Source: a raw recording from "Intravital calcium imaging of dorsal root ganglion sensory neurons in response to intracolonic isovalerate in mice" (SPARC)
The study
The authors expose the L6 dorsal root ganglion of isoflurane-anaesthetised NaV1.8-GCaMP6s mice by laminectomy, stabilise the spine, and image it by confocal microscopy at baseline and after isovalerate (200 µM) is given into the colon through a rectal catheter. To test for a serotonergic contribution, a separate group gets alosetron, a 5-HT3 receptor antagonist, 10 minutes before isovalerate. Males and females were used.

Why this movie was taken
It is one recording of many, collected to compare sensory neuron activity with and without alosetron; this mouse is in the alosetron plus isovalerate group. Single grey panel: GCaMP6s in NaV1.8 neurons, brighter when calcium rises. 247 frames, about 1 per second, 0 to about 250 s; 1.66 µm per pixel, field about 850 µm wide. The enema time and the protocol step covered (baseline, alosetron or isovalerate) are not recorded. Lightly smoothed, gamma 0.7, one contrast for the whole movie, movement not corrected; brightness cannot be compared between movies. Nobody chose it for what it shows, so it may be uneventful.

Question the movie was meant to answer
Do any neurons in the ganglion change calcium during this recording, and if so which, when and how?

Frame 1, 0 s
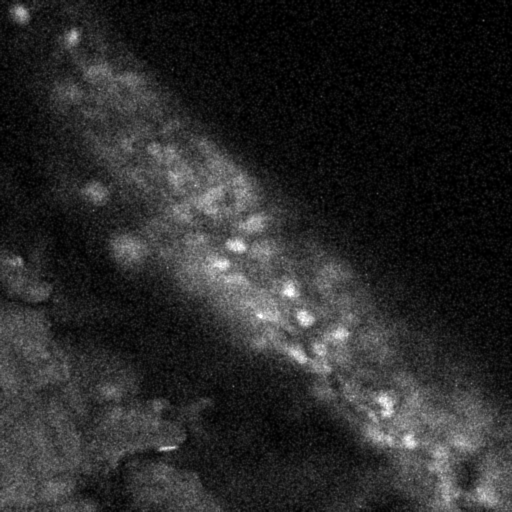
The L6 dorsal root ganglion lies across the field as a band of packed sensory neuron cell bodies, each a pseudounipolar cell with one branch to the periphery and one to the spinal cord. GCaMP6s is driven by NaV1.8, so it mainly reports nociceptors and other small-to-medium afferents. When spikes from the periphery invade a soma, voltage-gated calcium channels open and the indicator brightens, then fades over seconds as calcium is cleared. Only a minority of L6 neurons supply the colon, so few responders would be expected.

Isovalerate is a bacterial metabolite known from other work to excite gut enterochromaffin cells, which release serotonin onto 5-HT3 receptors on afferent endings. Alosetron blocks those receptors, testing how much of the signal takes that route.

At this moment about a dozen compact somata, roughly 20–30 µm across, stand out in the middle and one end of the ganglion, amid dimmer, blurred neighbours probably lying out of focus. One frame cannot tell whether the bright cells are firing, hold higher resting calcium, or simply express more indicator. The broad, faintly glowing tissue beside the ganglion is probably autofluorescent surrounding tissue. This frame serves as the reference; activity will have to appear as a change within an individual soma.

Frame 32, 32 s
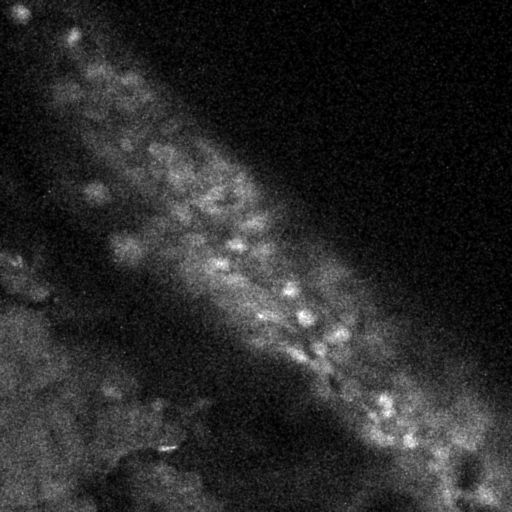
A few neurons fire briefly and separately in these 32 s, against a mostly resting ganglion. At about 6 s a soma roughly 30 µm across, in the half of the ganglion away from a close bright pair, brightens by about three quarters and is back at rest within 5 s. At 20–23 s a smaller soma, near the end that holds the pair, rises by about half. At about 30 s a dim soma between them rises and fades over a few seconds. Each jumps within about one or two frames and then decays more slowly, the shape expected when a short spike burst opens calcium channels and pumps and buffers then clear the calcium. Neighbours hold their level during each rise, which argues against focus.

Most of the bright somata show no such transient. Cells that hold their brightness for half a minute were probably not caught just after firing; more indicator, higher resting calcium or a place nearer the focal plane is likelier, although steady tonic firing could look the same.

Isolated bursts in single cells look like low-rate background discharge. In other work with GCaMP6s in a lumbar ganglion, about 10% of neurons in control anaesthetised mice were spontaneously active (PMC11017743). With the enema time unknown, neither isovalerate nor alosetron can be credited or excluded.

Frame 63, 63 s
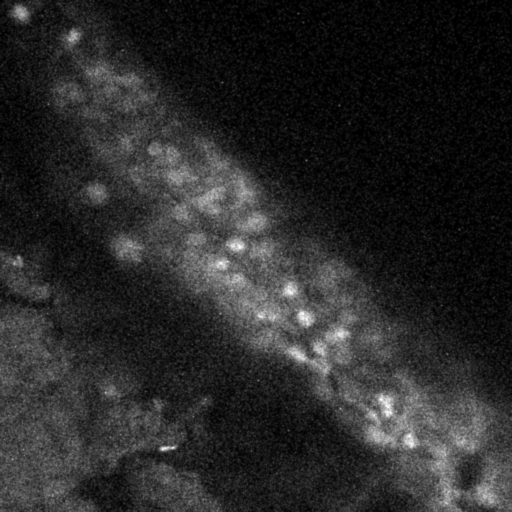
Scattered single-cell discharge continues through the first minute. The soma that fired at about 6 s fires again at 40 s, by a little over half, so it is an intermittently active neuron and not a chance flicker. At 48 s a dim cell nearer the bright pair gives a brief rise. At 54 s a large mid-ganglion soma brightens by about half, and at about 58 s an overlapping, flatter one does, so two neurons are packed closely there. A dim cell further along also rises at 57–58 s. Each is back near rest within about 3 to 6 s, which fits short spike bursts with quick calcium clearance.

The cells are spread out and mostly fire at different moments, with no large group brightening together. That argues against tissue movement or a common strong drive so far, and fits spontaneous discharge or weak, separate peripheral inputs.

The brightest somata, including the close pair, show no transients. One mid-ganglion soma has dimmed slightly together with the haze around it, which points to a slight change in focal plane and not to calcium. The ganglion therefore has a stable resting level with low-rate activity on top, against which a larger response should be recognisable.

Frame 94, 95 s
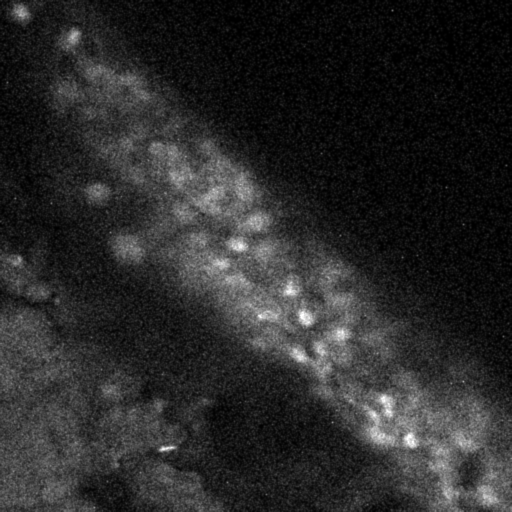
Many neurons now fire within about ten seconds, the first group activity in this recording. From 64 to 74 s about a dozen somata brighten, spread along roughly 0.8 mm of ganglion. An already bright soma near the steady pair flares at 66 s, and a previously indistinct soma about 70 µm away follows at 68 s, to about three times its resting signal. Near 69 s a mid-ganglion soma roughly doubles and a dim cell at the ganglion's margin roughly triples; a faint cell toward the far end rises too. The pair does not flare, so focus or movement is unlikely.

The responses differ in length. The mid-ganglion and margin cells fade over about 5 to 10 s, as after one short burst. The bright soma and its partner dip by 74 s, rise again at 75–77 s (the partner less than before), and return toward rest only by 90–95 s, so they probably kept firing. A mid-ganglion cell and two dim far-end cells join later, between about 74 and 98 s.

Near-simultaneous onset in distant cells suggests a common trigger, such as contraction or distension of an organ, a body movement or an enema. Gap-junction coupling through satellite glia might link neighbours but explains the spread less well. Colorectal neurons are under 10% of L6 neurons and lie scattered through the ganglion (PMC6513768), so colonic input is possible. Neither target nor trigger is recorded, so this cannot be assigned to isovalerate or called alosetron-resistant.

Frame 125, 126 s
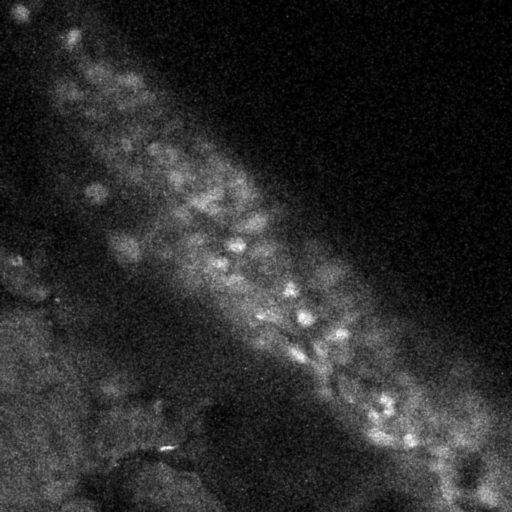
The group response has subsided, and neurons fire singly again. The last of its late joiners, in mid-ganglion, is back near rest by about 100 s. The already bright neuron near the steady pair flares at 102 s and again at 104–105 s, then declines to its usual level by about 112–114 s. Its close neighbours hold steady during this, so it is a calcium rise in one cell, probably two short bursts close together. Return to a stable resting level between bursts argues against steady tonic firing.

Its earlier partner also fires, but separately: it rises at 110–111 s by about three quarters, with smaller bumps to about 120 s. The delay of some 8 s weakens the case for coupling that always recruits both cells at once.

In mid-ganglion, a dim neuron adjoining a steadily bright soma gives a brief rise at 100 s, gone by about 102 s; its neighbours do not shift, so calcium is likelier than focus. The dim cell that fired at about 30 s fires again at 107 s, and another near the margin fires at 114 s. At 119 s one member of the steady pair brightens by about a third for a few seconds while the other does not, so even a soma that held steady until now can fire.

Such sparse, asynchronous activity could be spontaneous or evoked; without the enema time, neither isovalerate nor alosetron can be implicated.

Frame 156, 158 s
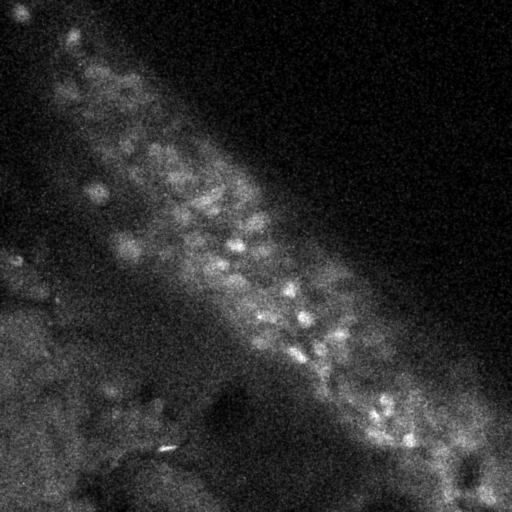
The ganglion stays at low-rate, scattered activity. Between about 128 and 141 s four dim or middling somata in different places give single weak rises, of roughly a third to a half, at about 128, 130, 136 and 140 s. Most last only a few seconds, as after a short burst. None coincides with a wider response.

The intermittently active neuron near the steady pair fires once more: it jumps at 150 s, peaks at 150–151 s and is back at rest by about 157 s, while the pair and other neighbours hold steady. The flare is shorter than the double one at 102–112 s, so probably fewer spikes; peak heights cannot be ranked because the signal reaches the top of the display range. Its bursts now begin at about 66, 75, 102 and 150 s, an irregular pattern that fits spontaneous discharge or intermittent peripheral input better than a sustained chemical drive, though neither is established.

Its earlier partner shows no clear rise, so the two cells again do not appear obligatorily coupled. No wider recruitment follows, but without the enema time this cannot be read as alosetron blocking a response.

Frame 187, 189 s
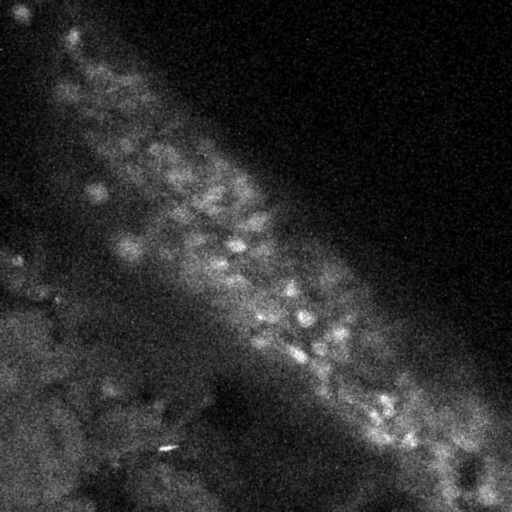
The ganglion is close to silent, with two clear exceptions. At 165 s a soma near the end with the steady pair, which also fired during the group response at about 71 s, brightens by a little over a third and fades within about 4 s. At 174–176 s the dim partner of the intermittently active neuron rises by about half and eases back over the next several seconds. The active neuron itself does not flare between 158 and 189 s. The partner has therefore fired without it, as the active neuron fired without the partner at 150 s; the two somata can discharge independently, so their earlier joint firing more probably came from a shared input than from fixed coupling.

There is no sign of a building, sustained drive. One bright soma at the ganglion's margin has grown gradually brighter, by about a quarter since 110 s, while a round body beyond the far end has dimmed by about a third since the start. Opposite slow drifts in different places look more like a slow tilt of the focal plane than calcium, although a slow calcium change in one cell is not excluded.

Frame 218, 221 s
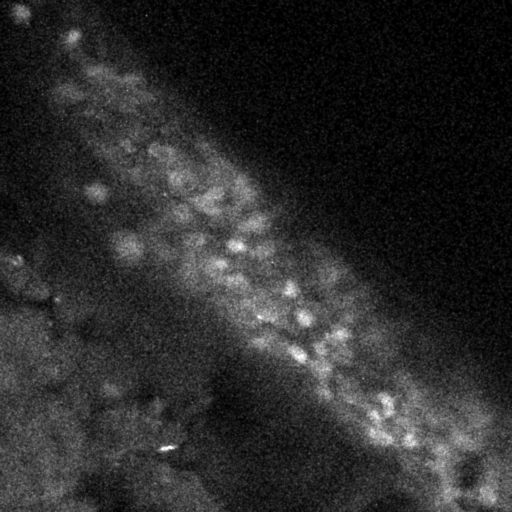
Several neurons fire again, some of them together. The intermittently active neuron near the steady pair rises at 197 s, falls back partway, and flares again at 201 s before reaching rest by about 207 s: two short bursts about 4 s apart, some 47 s after its last. At that second burst the large mid-ganglion soma that fired at 54 s brightens by about four fifths, and two dimmer mid-ganglion cells rise by about 40%. The steady pair does not change then, so focus is unlikely. Four distant cells peaking within about a second suggests a brief shared input, much smaller than the one at 64–74 s, though a chance overlap is possible.

Single-cell firing follows. At 212 s the member of the pair that fired at 119 s brightens by about a third, again without its neighbour. At 217 s the large mid-ganglion soma fires once more, by about three quarters, and a dim cell nearer the margin that fired at about 30 and 107 s rises with it. All fade within a few seconds, as after short bursts with normal calcium clearance.

Every cell returns to rest between events, so there is still no sign of a sustained chemical drive, but spontaneous firing and peripheral input cannot be separated. The active neuron's earlier partner shows no clear rise.

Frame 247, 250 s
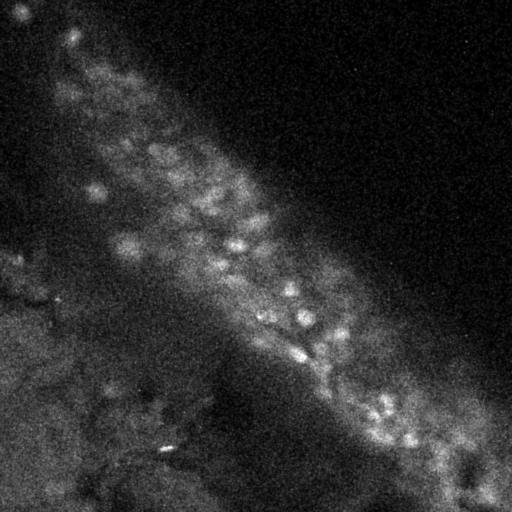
The ganglion ends the recording at low activity, with a few single-cell rises. At 226 s a soma in the half away from the steady pair brightens by about a third; at 228 s a small mid-ganglion cell that also fired at 64 s rises by about 40% and fades over some 5 s; at 239 s a cell at the end of the ganglion near the pair gives a brief rise. The intermittently active neuron stays at rest, so nearly 50 s pass after its 201 s burst without another, matching its longest earlier gap. Its former partner is also silent. Most bright mid-ganglion somata end near their starting level, which fits stable differences in expression, resting calcium or depth, though steady firing is not excluded.

Over the whole movie about 30 somata gave at least one short calcium rise, most of them once or twice. The main event was recruitment of about a dozen cells at 64–74 s, with some staying active to about 95 s; a smaller group fired at 201 s. No maintained response followed. The clustering suggests a transient common input on top of sparse background discharge. That could be gut or bladder movement, a body movement, an enema or a weak isovalerate response; the unrecorded enema time prevents choosing between them or judging 5-HT3 blockade.

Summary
L6 dorsal root ganglion neurons carry signals from peripheral organs, including the colon, to the spinal cord. Spikes invading a soma open calcium channels, and GCaMP6s brightens in NaV1.8 neurons, mostly nociceptors, until calcium is cleared. For the first 63 s scattered neurons gave short, separate rises (for example at 6, 21, 30, 40 and 54 s). At 64–74 s about a dozen neurons along roughly 0.8 mm of ganglion fired nearly together. Some faded within 5–10 s; two about 70 µm apart near a steady bright pair rose again at 75–77 s and returned toward rest by 90–95 s, and a few cells joined late. Single-cell firing then resumed: the more active of the two fired again at 102–107, 150, 197 and 201 s, its partner at about 111 and 175 s. A smaller group fired together at 201 s. A few isolated rises followed up to 239 s. Most of the brightest somata kept nearly the same resting signal, probably through stable indicator expression, resting calcium or depth. This looks like sparse background discharge with one clear, transient episode of group recruitment and no sustained response.

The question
Partly answered. Yes: about 30 somata showed at least one short calcium rise, mostly of a third to a doubling and lasting a few seconds. The clearest change was at 64–74 s, when about a dozen cells in all parts of the ganglion rose, the largest to about three times its resting signal. Onsets cluster there far more than chance placing would give, and nearby steady somata did not flare, which argues against focus or movement. Cause remains unanswered: the enema time and protocol step are unknown, so spontaneous firing, gut or bladder movement, an enema and a weak isovalerate response cannot be separated, and one mouse cannot show an alosetron effect. Very brief, weak or out-of-plane events may be missed, and the brightest flares reach the display limit, so their peaks cannot be ranked.

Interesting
1. About a dozen distant neurons fired within ten seconds at 64–74 s. A shared peripheral input, such as contraction or distension of an organ, is likelier than local coupling because the cells span most of the ganglion. That they fired together is fairly certain; the trigger is unknown. Colorectal neurons are a scattered minority, under 10%, of L6 neurons (PMC6513768), so retrograde tracing from colon and bladder with pressure recording and a logged enema time would test it.

2. Two neurons about 70 µm apart rose within 2 s of each other at 66–68 s, then fired independently: one alone at 102, 150 and 197–201 s, the other about 8 s after the 102 s flare and alone at 175 s. This argues against obligatory coupling through satellite glia and for a common input that drives both only when strong. Confidence is moderate, from one pair. Gap-junction blockers and graded stimulation would help.

3. A few round, soma-like bodies lie outside the packed band, two beside it and two beyond one end. They show no clear transients, only slow drift, one dimming by about a third, probably with focus. They could be ectopic sensory neurons along the root or nerve, or cells at the ganglion's edge where the band is out of plane. Confidence is moderate that they are cells, low on identity. A z-stack and neuronal staining would tell.

